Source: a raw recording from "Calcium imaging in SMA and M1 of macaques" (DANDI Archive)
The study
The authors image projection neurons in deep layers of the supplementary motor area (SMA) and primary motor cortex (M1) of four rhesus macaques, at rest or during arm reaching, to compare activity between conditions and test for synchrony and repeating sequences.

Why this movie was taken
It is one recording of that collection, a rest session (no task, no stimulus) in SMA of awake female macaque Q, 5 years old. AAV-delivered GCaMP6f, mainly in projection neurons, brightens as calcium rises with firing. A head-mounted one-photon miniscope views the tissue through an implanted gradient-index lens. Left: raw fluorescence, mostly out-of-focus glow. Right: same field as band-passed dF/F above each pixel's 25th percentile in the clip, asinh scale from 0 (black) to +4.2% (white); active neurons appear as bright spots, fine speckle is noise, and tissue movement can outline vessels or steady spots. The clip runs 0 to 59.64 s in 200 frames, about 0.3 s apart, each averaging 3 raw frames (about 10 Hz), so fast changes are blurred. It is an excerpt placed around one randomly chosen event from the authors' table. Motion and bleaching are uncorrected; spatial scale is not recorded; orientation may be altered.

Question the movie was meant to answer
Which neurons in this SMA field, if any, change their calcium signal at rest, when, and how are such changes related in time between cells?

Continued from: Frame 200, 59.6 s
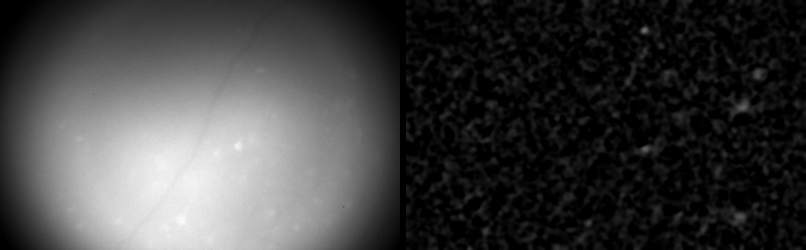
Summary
Deep-layer SMA projection neurons fire at rest in separate bouts. Spiking admits calcium, which GCaMP6f reports first as brighter somata and, in stronger bouts, dendrites. The signal fades as firing slackens and calcium is cleared.

Three cells are raised at 0.0 s. A pyramidal neuron fires strongly from 2.4–3.0 s, loading its soma and apical and basal dendrites. Others follow, including a cell at 7.5 s and a neighbour that surges at 8.4 s. Several cells become active at 10.2–11.1 s, including one at the opposite edge. The surging neuron fires again at 15.6–16.2 s, clears by about 25.2 s, and returns weakly at 36.6 and 59.0 s. One edge neuron, active at the start, recurs near 5.7, 18.0, 21.9, 25.2, 29.7, 43.8 and 49.5 s, at irregular intervals. The neuron beside the dark speck fires at least seven small bouts. Near silence at 42.6 s ends with a cluster at 42.9–44.7 s that includes a second edge neuron with a long dendrite. A third edge dendrite lights up near 50.9 and 57 s.

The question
The movie answers this partly. It clearly shows that some neurons change calcium at rest, most of them repeatedly, while most labelled cells stay near baseline at any moment. Timing is mostly staggered. Near-coincident onsets occur at 10.2–11.1, 18.0, 21.3–21.9 and 42.9–44.7 s, but among 49 detected onsets the largest cluster, five within 1.25 s, was no larger than expected when each cell's onsets were shuffled in time (mean 4.4, p about 0.4). I found no clear field-wide synchrony among these cells or established repeating sequence, though one minute and slow sampling cannot exclude either. Slow drift below half a pixel produces the vessel outline and faint marks at bright somata, mainly at 34–42 and 54–60 s; the abrupt onsets are not drift. Other recordings of macaque motor cortex also find firing lower at rest than during movement (PMC8271144).

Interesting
1. Long dendrites rise at 3.0, 18.3, 43.5–47.1, 50.9 and 57 s, and where their soma or base is in view they usually fade before it. This could reflect back-propagating spikes or dendritic calcium spikes, with faster clearance in thin branches. In mouse layer 5 slices, GCaMP signals reached distal dendrites reliably only when somatic spiking exceeded 50 Hz (PMC6974354). I am confident of the dendritic signals but not the mechanism. Faster imaging with dendritic and somatic recording would test it.

2. Somatic calcium decays at different rates: raw decay constants range from about 1 s (the 7.5 s cell) through 3 s (the surging neuron) to 4–5 s (the opposite-edge cell and one initially active cell). Tapering firing, slow extrusion or buffering by GCaMP could explain this. The difference is clear; its cause is uncertain. Simultaneous electrophysiology and comparison across expression levels would separate them.

3. The whole field's diffuse glow, which the right-hand view removes, brightens near 6, 18 and 50 s as the recurring edge neuron fires (correlation about 0.6 over the minute). It might be neuropil activity tied to that cell, but blood volume or illumination could contribute, so my confidence is low. Motion-corrected full sessions, a calcium-independent reference channel and muscle or pupil recordings would test it.

